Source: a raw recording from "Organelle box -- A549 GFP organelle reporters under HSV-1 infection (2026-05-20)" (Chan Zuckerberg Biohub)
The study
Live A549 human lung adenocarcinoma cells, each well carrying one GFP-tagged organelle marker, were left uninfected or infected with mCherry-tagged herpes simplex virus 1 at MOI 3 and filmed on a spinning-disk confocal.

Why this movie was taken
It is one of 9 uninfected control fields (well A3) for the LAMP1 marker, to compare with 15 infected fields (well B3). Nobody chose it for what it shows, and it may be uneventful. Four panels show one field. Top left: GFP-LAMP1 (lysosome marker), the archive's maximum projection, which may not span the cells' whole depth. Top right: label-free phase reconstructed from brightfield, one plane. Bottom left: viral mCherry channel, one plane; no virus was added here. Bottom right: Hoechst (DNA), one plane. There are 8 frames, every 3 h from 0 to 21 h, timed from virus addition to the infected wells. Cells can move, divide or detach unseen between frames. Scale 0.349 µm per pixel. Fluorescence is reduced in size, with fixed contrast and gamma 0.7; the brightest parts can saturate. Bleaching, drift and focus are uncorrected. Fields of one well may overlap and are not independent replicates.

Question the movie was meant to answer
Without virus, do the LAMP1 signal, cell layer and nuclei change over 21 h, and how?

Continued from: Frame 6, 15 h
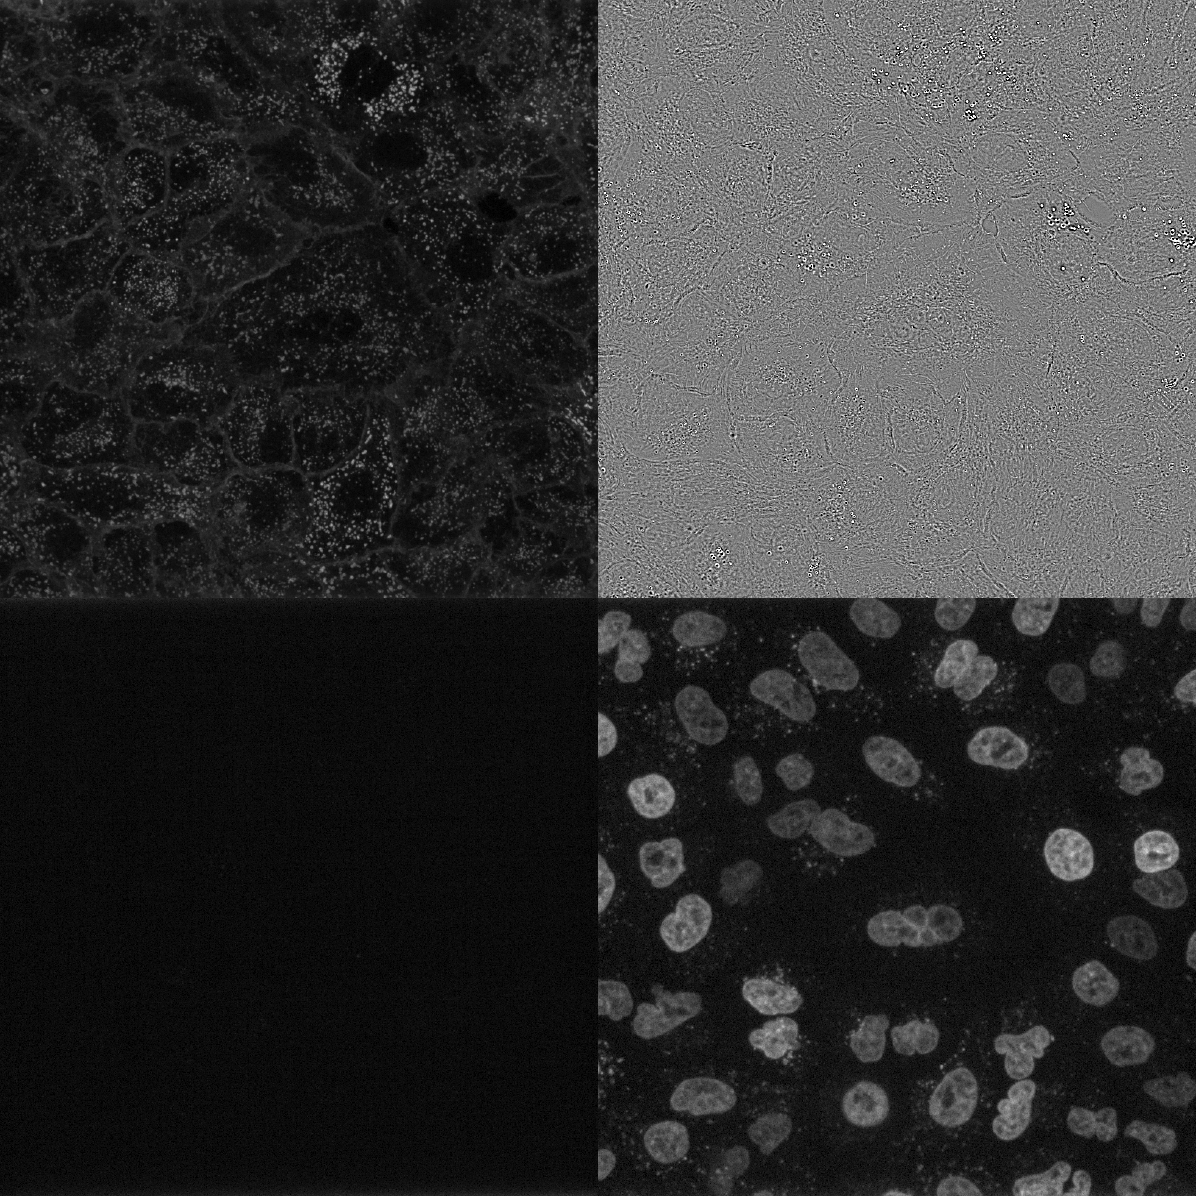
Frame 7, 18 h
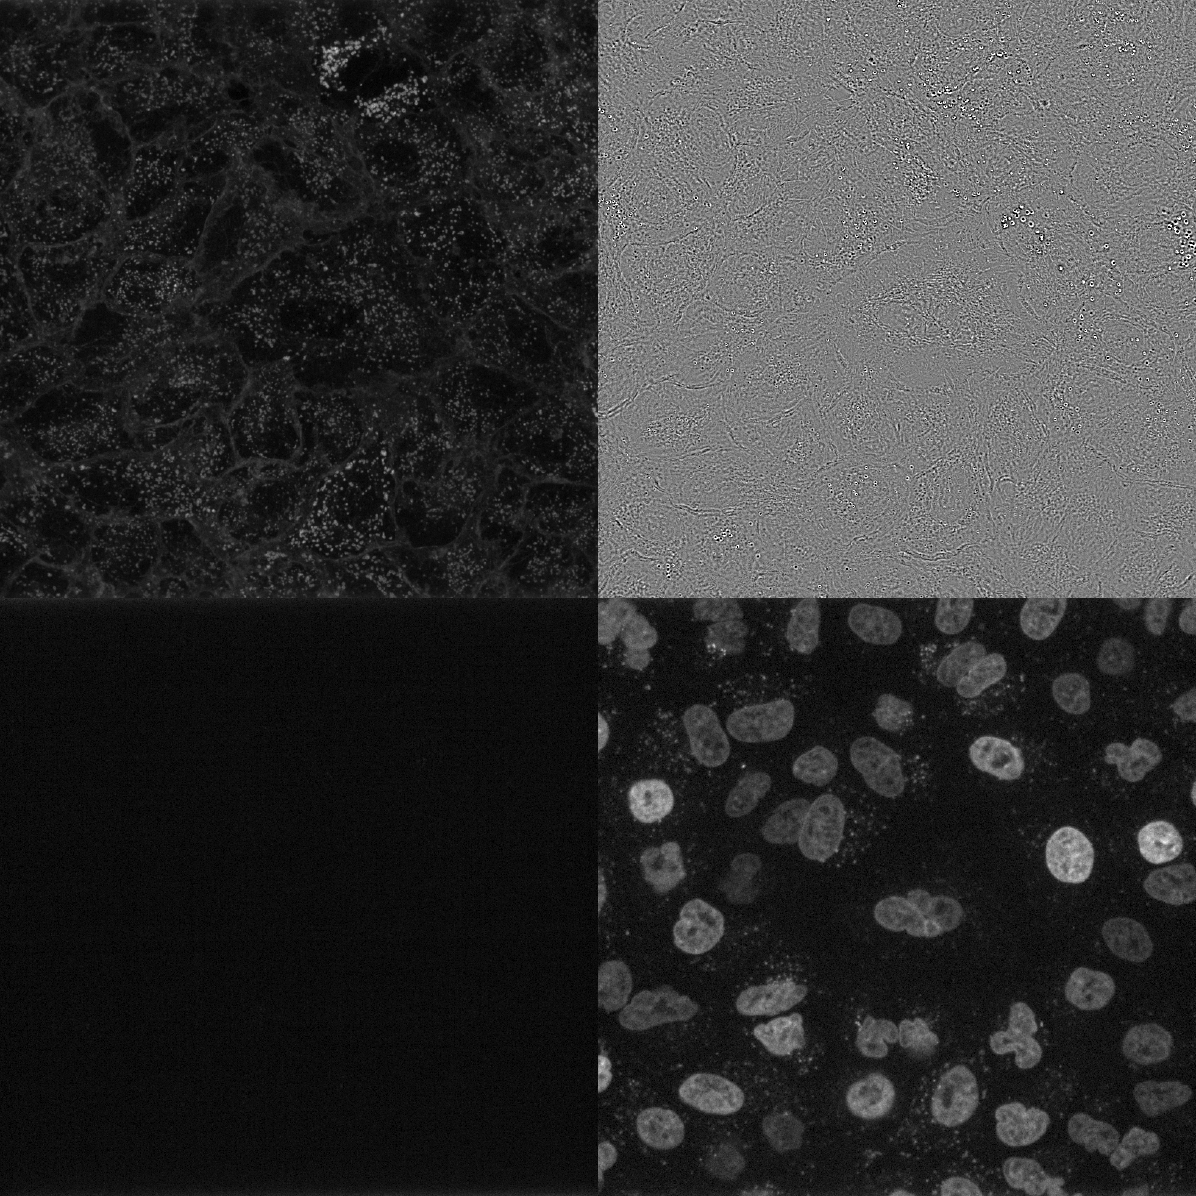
The uninfected layer has sealed its last clear gap, in the upper right, and is now rearranging within a sheet that is continuous apart from pinholes. No rounded cell or clear mitotic figure is visible, but at the top edge a single oval nucleus has been replaced by two facing nuclei with a LAMP1-lined border between them, so a cell there probably divided unseen. Crowding may be slowing division, yet mitosis lasts only about an hour and could fall between frames. A small nucleus above the multinucleated cell is also new; migration, a shift into focus or unseen division could each explain it.

In the densest LAMP1 cell, the two lysosome clusters persist on opposite sides of the still-overlapping nuclei. Such a stable arrangement would fit two centrosomes each holding its own pool through inward transport on microtubules, but it does not settle whether this is one binucleate cell or two daughters. Hoechst specks flank the nuclei in the same places as the lysosomes, in keeping with dye held there.

The multinucleated cell's lobes stay together in a short row, slightly more compact than before (about 33 µm long against 36 µm at 15 h). LAMP1 elsewhere remains punctate, and mCherry stays dark.

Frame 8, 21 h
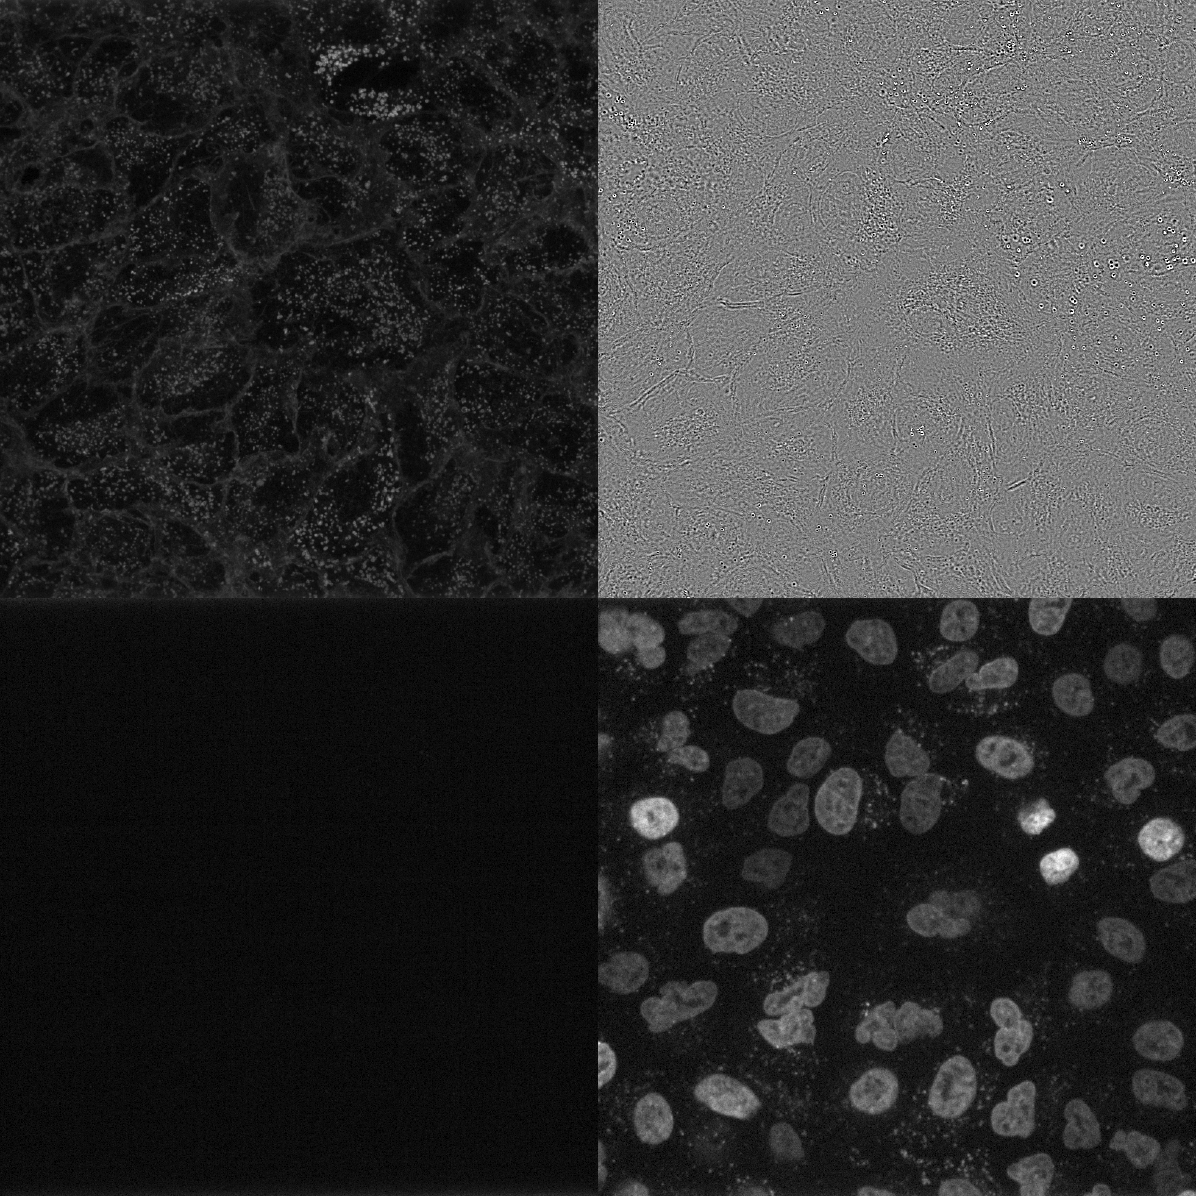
The uninfected sheet is still dividing after sealing its gaps, so confluence has not stopped the cell cycle, and one cell has run through nearly a whole cycle in view. Beside the multinucleated cell, one large, Hoechst-bright nucleus has given way to two small, very bright nuclei, as expected of recent daughters with still-compact chromatin. That parent nucleus traces back to one of the small pair in the right-hand island at 0 h. By 18 h it had grown from about 100 to 270 µm² and its Hoechst total had roughly doubled, as DNA replication predicts, although a single plane measures DNA only roughly. A cycle of a little over 18 h is close to the 23.6 h doubling reported for A549 (PMC7781920). Its probable sister is large and bright but undivided, so the two have drifted out of step. In the upper left, two small lobed nuclei replace a larger oval one, probably another division. An overlapping pair above the multinucleated cell has separated, suggesting that crowded cells are sliding past one another.

In the densest LAMP1 cell, lysosomes stay in two clusters flanking the nuclei, which now overlap less but still touch, with no clear border between them. The multinucleated cell's lysosomes have gathered more beside its nuclear cluster, probably through inward transport.

Over 21 h, the layer filled in and nuclei increased, while LAMP1 stayed punctate without a sustained, layer-wide redistribution. mCherry stays dark.

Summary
A549 cells crawl and divide while endocytosis and autophagy feed lysosomes, which motors move along microtubules. Here the uninfected cells turned an open sheet into a continuous one: clear gaps fell from about 32% of the field at 0 h to 10% at 9 h and 1-2% from 15 h, with only pinholes by 18 h. Division and spreading, notably by a multinucleated cell, both contributed, and cells entering the field helped. Mitotic cells drew back onto retraction fibres; one with clumped chromosomes at 12 h became two cells separated by a LAMP1-lined border at 15 h. One nucleus, small and newly formed at 0 h, grew nearly threefold in area and had divided by 21 h, so a cell completed almost a full cycle in view and the sealed sheet was still dividing. LAMP1 stayed in puncta, often perinuclear. The clearest rearrangement was in one lysosome-rich cell: a crescent at 6 h, a ring around one nucleus at 9 h, then two clusters flanking two nuclei from 12 h to 21 h.

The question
Yes for the layer and nuclei, but only partly for LAMP1. Nuclei in view roughly double by eye, from about 30 to a little over 60, counting edge nuclei and the multinucleated cluster as one; division explains part of this, with immigration unmeasured. Covered area per nucleus therefore falls by about 30%, and some later nuclei are deeply lobed. LAMP1 remains punctate, without a sustained layer-wide redistribution. The typical punctum is about 30% dimmer at 21 h and slightly softer, not finer. Three sister control fields dim by about 25-30% in the same way, so bleaching, focus and changing cell height are likelier than lysosome loss, but cannot be separated here. mCherry stays at background throughout, whereas it rises strongly in an infected field. These fields share one well, so they are not independent replicates.

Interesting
1. The multinucleated cell keeps its nuclear lobes together for 21 h without a visible division while neighbours divide; a second cluster of abutting lobes appears at the upper-left corner. It may be arrested: in A549 cells, failed cytokinesis makes caspase-2 cleave MDM2, which stabilises p53 (PMC5287111), although other work finds no arrest from failed division itself (PMC554097). Multinucleation is likely; arrest is a guess. Longer filming with a FUCCI cell-cycle reporter and p21 staining would test it.

2. One cell holds far denser LAMP1 than its neighbours, and its two nuclei still touch nine hours after they first appear. It could have more lysosomes or simply express more GFP, and it could be binucleate after failed cytokinesis. Density is clear, cause and binucleation uncertain. LysoTracker, endogenous LAMP2 and membrane staining would separate these.

3. Several nuclei after probable divisions stay lobed for six hours or more, including the 12 h mitotic cell's pair, so brief envelope reassembly is not enough. A sister control field at 21 h has mostly smooth nuclei, which makes a uniform effect of light less likely. Segregation errors, crowding or normal variation in this line remain possible. Lobing is clear, cause unknown. Unilluminated wells, lamin and γH2AX staining, and minute-scale H2B imaging would help.

